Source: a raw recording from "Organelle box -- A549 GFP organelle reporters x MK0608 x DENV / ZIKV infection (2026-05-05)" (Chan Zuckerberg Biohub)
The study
Live A549 human lung adenocarcinoma cells carrying one GFP organelle marker and one mCherry virus reporter are imaged with or without dengue or Zika virus, and with MK-0608 (an inhibitor of viral genome replication) or its solvent DMSO.

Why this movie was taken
It is one of 16 fields of the uninfected, DMSO control (well F2), for comparison with uninfected MK-0608 (F3) and Zika plus DMSO (F4) wells. Fields of one well may overlap and are not independent replicates. Top left: GFP-TOMM20, mitochondrial outer membrane (maximum projection, possibly not the cells' whole depth). Top right: label-free phase, one plane. Bottom left: mCherry pAL17, a Zika translocation sensor; from general knowledge, such sensors are anchored in the endoplasmic reticulum and move into the nucleus once cut by the viral protease. Bottom right: merge, GFP green, mCherry magenta. Spinning-disk confocal, 0.353 µm per pixel. Only 4 frames, at 0, 6, 12 and 18 h after the first, so cells can move, divide or detach unseen between them. Fluorescence is reduced in size, gamma 0.7, fixed contrast, and can saturate; bleaching, drift and focus are uncorrected. It was not chosen for what it shows and may be uneventful.

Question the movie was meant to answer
Without virus or drug, what do the cells, their mitochondria and the sensor's distribution look like over 18 h, and does anything change?

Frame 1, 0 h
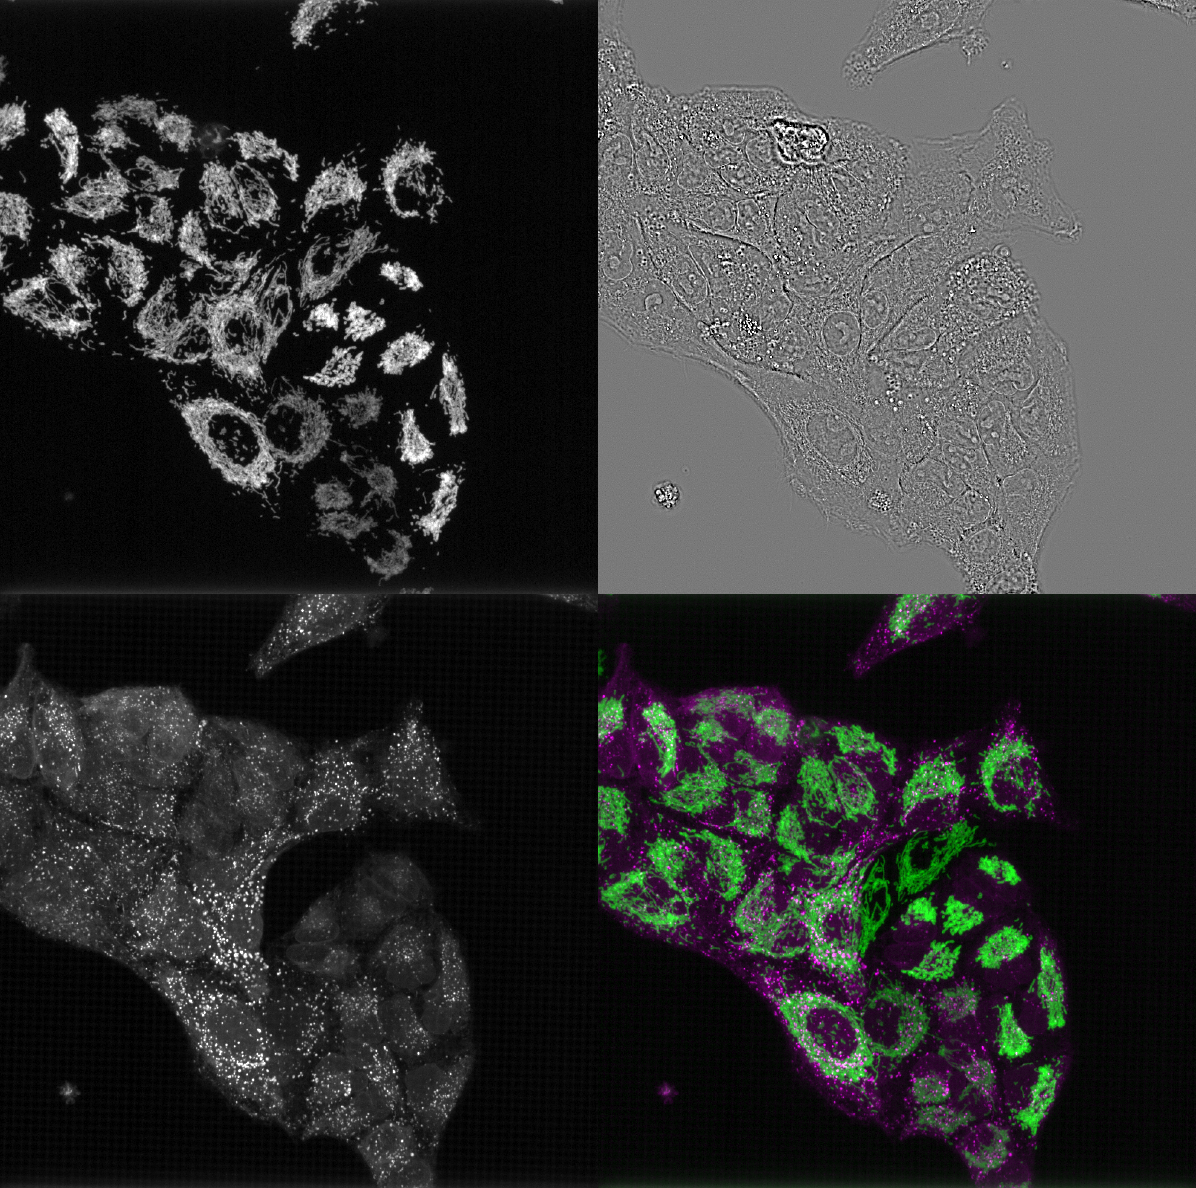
These A549 cells are growing as a cohesive epithelial island with free edges, and they carry two reporters. GFP-TOMM20 marks the mitochondrial outer membrane, and mCherry pAL17 should stay tethered to the ER until a viral protease cuts it and sends it to the nucleus. With no virus and only DMSO, this well sets the baseline: how far mitochondria, sensor and cell number drift on their own over 18 h.

The colony looks largely healthy at the start. In phase, most cells are flat, with intact nuclei and nucleoli, while one refractile, rounded body on the sheet with little TOMM20 is probably a dying cell or its remains. Mitochondria form threadlike networks around the nuclei in large, spread cells, but compact clusters in the smaller cells of the lower lobe, perhaps because those cells are more crowded or thicker. TOMM20 brightness differs between neighbours, probably reflecting uneven expression.

The sensor shows no clear nuclear accumulation, as expected without protease. It gives a diffuse signal plus bright puncta, which may be lysosomes holding acid-stable mCherry or aggregates; no marker here distinguishes them. Its level also varies, and a few cells between the lobes have mitochondria but almost no sensor, so they could not report cleavage.

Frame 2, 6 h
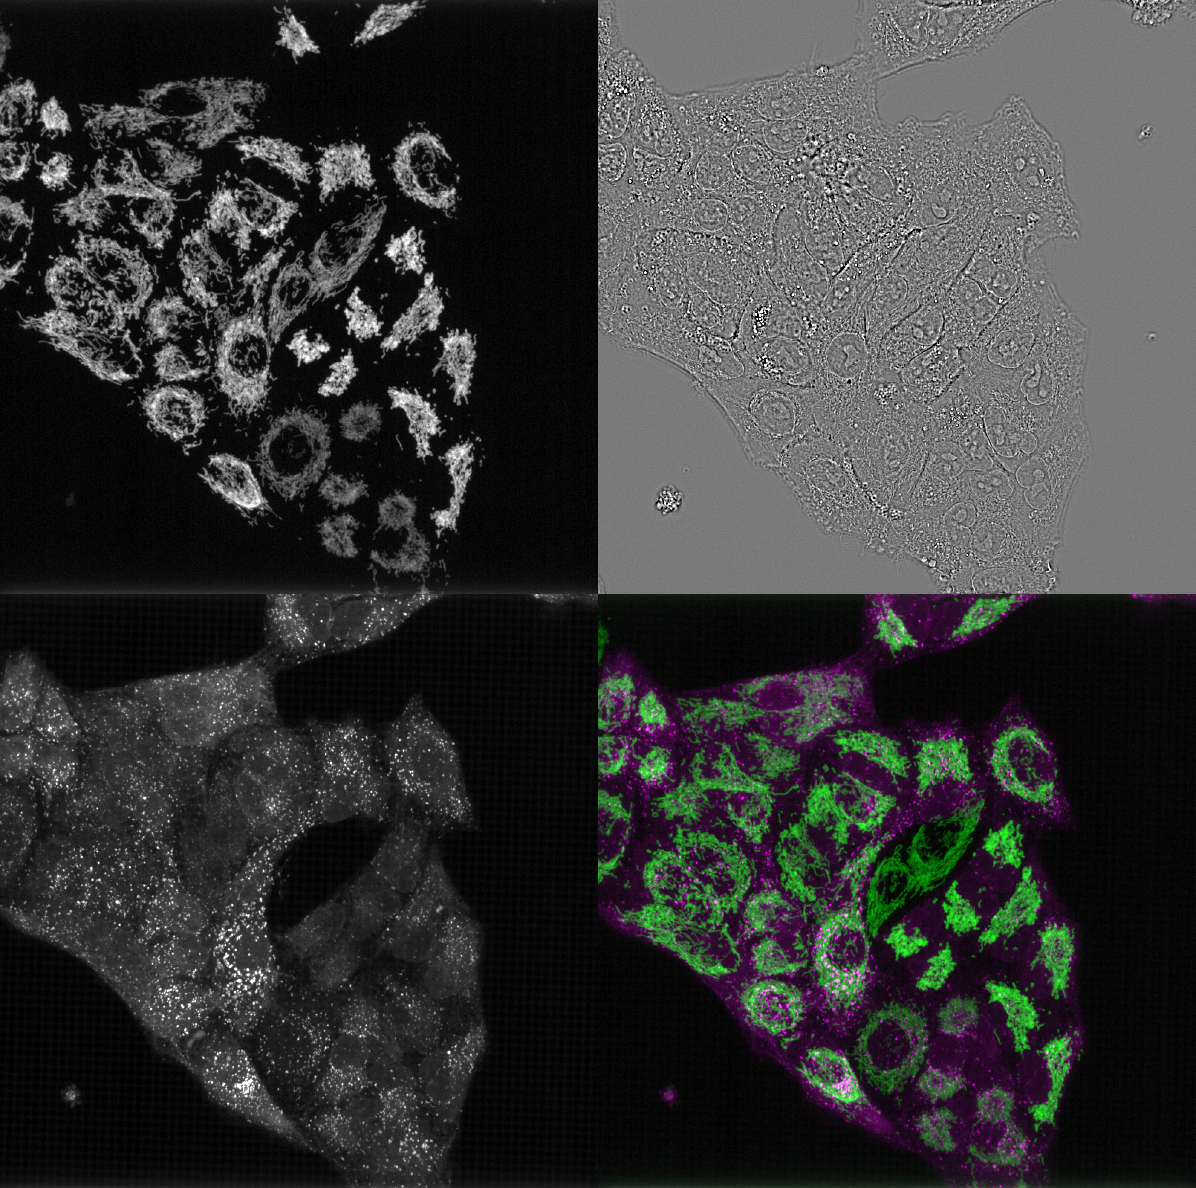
The uninfected sheet is spreading and rearranging rather than deteriorating. A broad, flat cell now bridges the upper edge to the formerly separate cells above, while the lower lobe has advanced into the notch beside the pointed edge cell. This fits ordinary A549 migration and adhesion, perhaps helped by growth. The large, sensor-bright cell on the lower free edge has been replaced by two smaller bright cells, possibly daughters, but an unseen migration would look similar.

The refractile body has collapsed or been cleared, leaving granular material in about the same place. This supports a dying cell or remnant, without revealing whether neighbours engulfed it.

Mitochondria have been repositioned as cells changed shape, but they remain threadlike, with no widespread fragmentation. The sensor still shows no clear nuclear accumulation, and its puncta persist. The elongated sensor-poor cells remain dark despite retaining TOMM20, suggesting a stable expression difference rather than a brief loss of signal.

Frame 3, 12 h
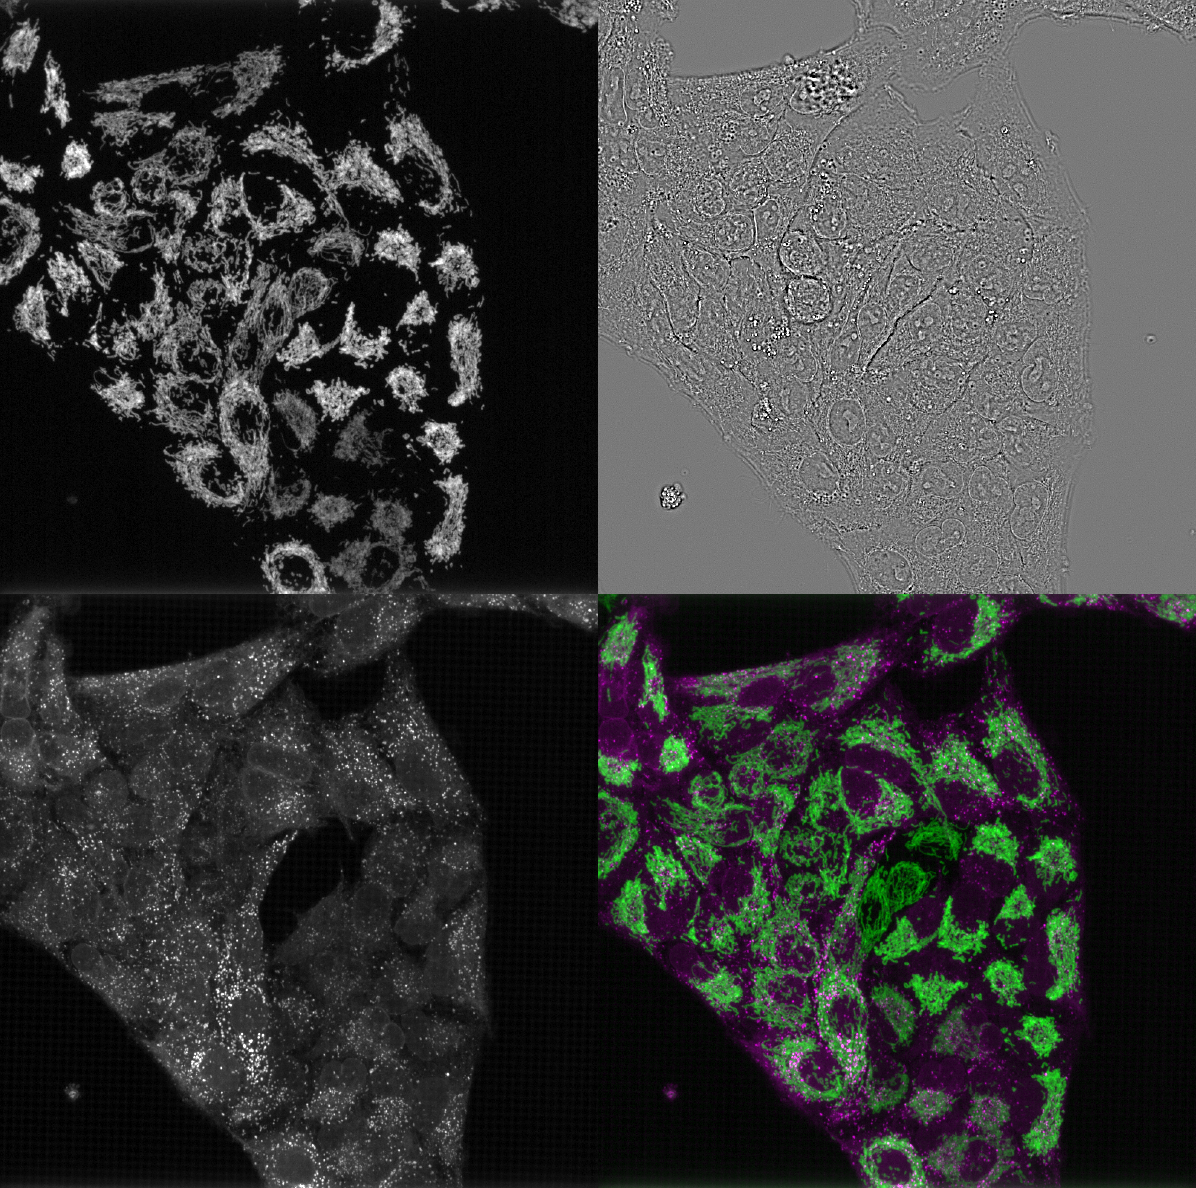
The uninfected sheet keeps closing its gaps. The deep notch in its outer edge has filled, and the pointed edge cell is now part of a nearly continuous, smoother margin with a thin spread lamella. The cells above also join more broadly, leaving a small inlet. Migration and spreading probably drive this, perhaps with growth.

The sensor-poor patch now holds three TOMM20-positive cells where it held two: the larger upper one has been replaced by two smaller cells, most simply its daughters, although no mitosis was caught and a cell could have moved in. All three still lack detectable sensor. Two adjacent rounded cells elsewhere inside the sheet could also be recent daughters.

A new granular, rounded body near the upper edge is probably a dying cell or debris, so limited turnover continues; it could also be the earlier material displaced.

Mitochondria follow cell shape: the punctate, sensor-bright cell has moved about 23 µm toward the lower edge, with a more elongated TOMM20 network. Filaments persist, so compact clusters look more like packing than fragmentation. The sensor remains punctate and diffuse. Nuclei of the lower-edge cells look smooth because they lack puncta, but they are no brighter than the cytoplasm beside them, so nothing suggests cleavage.

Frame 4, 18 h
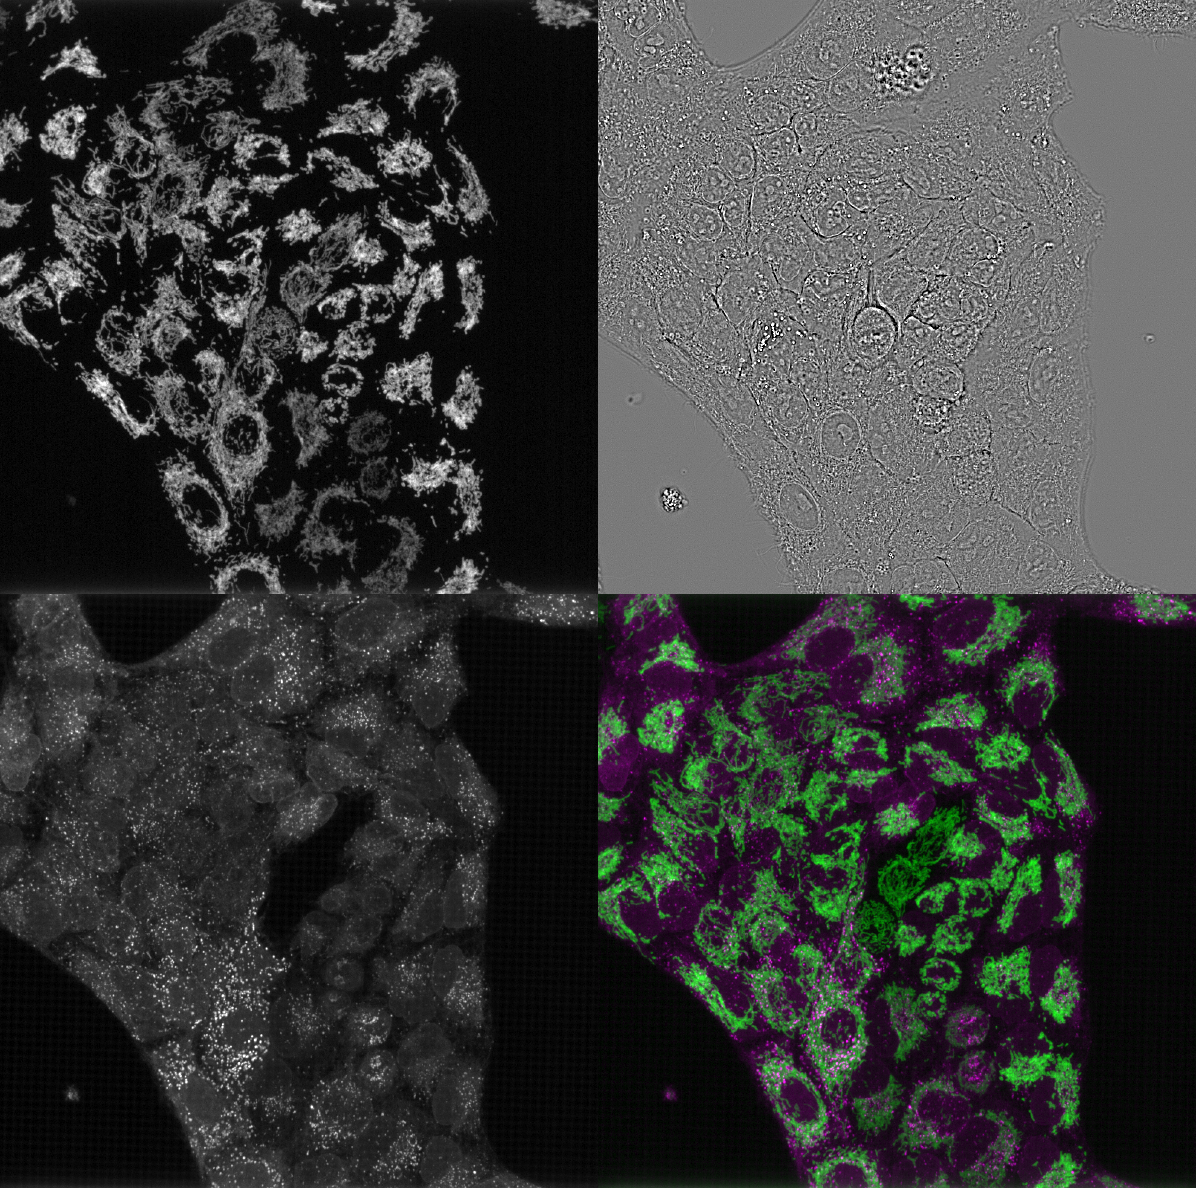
The uninfected sheet has now joined the cells above it. The small inlet has closed, the gap along the upper edge has narrowed, and the lower margin has moved outward; cells cover about 71% of the field, against 64% at 12 h, so migration, spreading and probably growth continue.

Proliferation now has better support. One of the three sensor-poor cells has rounded to about 16 µm, with a drawn-out tail; its nuclear outline and nucleoli are gone, a row of dense material crosses its middle, and TOMM20 fills it apart from a small central gap. This looks like metaphase, though no DNA marker confirms it. Lower in the sheet, two small, round, TOMM20-dim cells lie side by side, each with two sensor clusters; they could be new daughters or cells themselves in mitosis. A compact cell nearby has a TOMM20 ring around a similar pair of clusters, so it may be dividing too, but granular material and short mitochondrial pieces beside it leave local stress or death possible.

The two rounded cells seen at 12 h are no longer evident as a pair, consistent with daughters respreading. The granular body persists near the upper cells, displaced and now surrounded by sheet. Elsewhere mitochondria stay threadlike.

The sensor remains diffuse and punctate, with nuclei no brighter than nearby cytoplasm. Its puncta have dimmed steadily since 0 h while the diffuse signal has held, perhaps through turnover or dilution, although bleaching and focus are not excluded. Over 18 h, the baseline is remodelling, probable division and limited turnover without sensor translocation.

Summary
Uninfected A549 cells form a cohesive epithelial sheet that keeps its contacts while its free edges move; it covers about 50% of the field at 0 h and 71% at 18 h. At 0 h the sheet has a deep notch and separate cells above it. By 6 h a flat cell bridges that upper gap, by 12 h the notch has filled, and by 18 h the inlet above has closed. Migration, spreading and probably proliferation drive this. A rounded cell at 18 h with a dense row across its middle is probably in metaphase; paired cells at 6, 12 and 18 h are only candidate daughters.

TOMM20 shows mitochondria following cell shape, spread around nuclei in flat cells and packed together in compact ones. Sensor pAL17 stays diffuse and punctate, with cell-to-cell differences in level. A granular, probably dying body or remnant disperses between 0 and 6 h, and another is present at 12 and 18 h. At 18 h a compact cell with ring-like mitochondria, possibly dividing, lies beside granular debris. Overall, the sheet remodels with limited turnover and no general deterioration.

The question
The movie largely answers it. All four frames show mostly flat, attached cells with threadlike or clustered mitochondria and a punctate, diffuse sensor without nuclear accumulation. Nuclei of the lower-edge cells are no brighter than the cytoplasm around them, whereas in a Zika plus DMSO field many nuclei become several times brighter than their surroundings by 18 h. What changes is cell arrangement, crowding and gap closure. Sensor puncta also dim by about a third while the diffuse signal holds. Puncta dim in two other fields of this well and, less, in one uninfected MK-0608 field, so this drift is not an effect of virus; bleaching, focus and real turnover remain possible causes. Without a nuclear marker, weak translocation is not excluded. Six-hour gaps hide divisions and deaths. One field gives a baseline, but cannot show effects of virus, MK-0608 or DMSO itself.

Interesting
1. A patch with sensor no brighter than empty background persists, with two TOMM20-positive cells at 0 and 6 h and three at 12 and 18 h, one of them probably in metaphase at 18 h. Reporter silencing or loss may be inherited within a clone. Persistence is fairly certain, division likely but not seen through. Frequent imaging with lineage tracking, then sorting and reporter genotyping, would test this.

2. Compact mitochondrial clusters occur in two kinds of cell in the lower lobe: TOMM20-bright cells with weak sensor, and TOMM20-dim cells whose sensor is nearly as strong and punctate as in large, spread cells. Compaction therefore does not simply follow sensor level; crowding or thickness may shape the clusters, and clonal differences the two reporter levels. The two groups are clear at 0 h, their cause unknown. Full-depth stacks at controlled densities, with lineage tracking, could separate these.

3. Smooth, nucleus-sized areas carry diffuse sensor signal in several cells in every frame, without infection, at up to about the level of nearby cytoplasm. This may be out-of-plane ER, uncleaved sensor leakage or low background cleavage; confidence in any one is low. A nuclear dye, thin optical sections, a cleavage-resistant sensor and immunoblotting would distinguish them and help set a threshold for Zika wells.

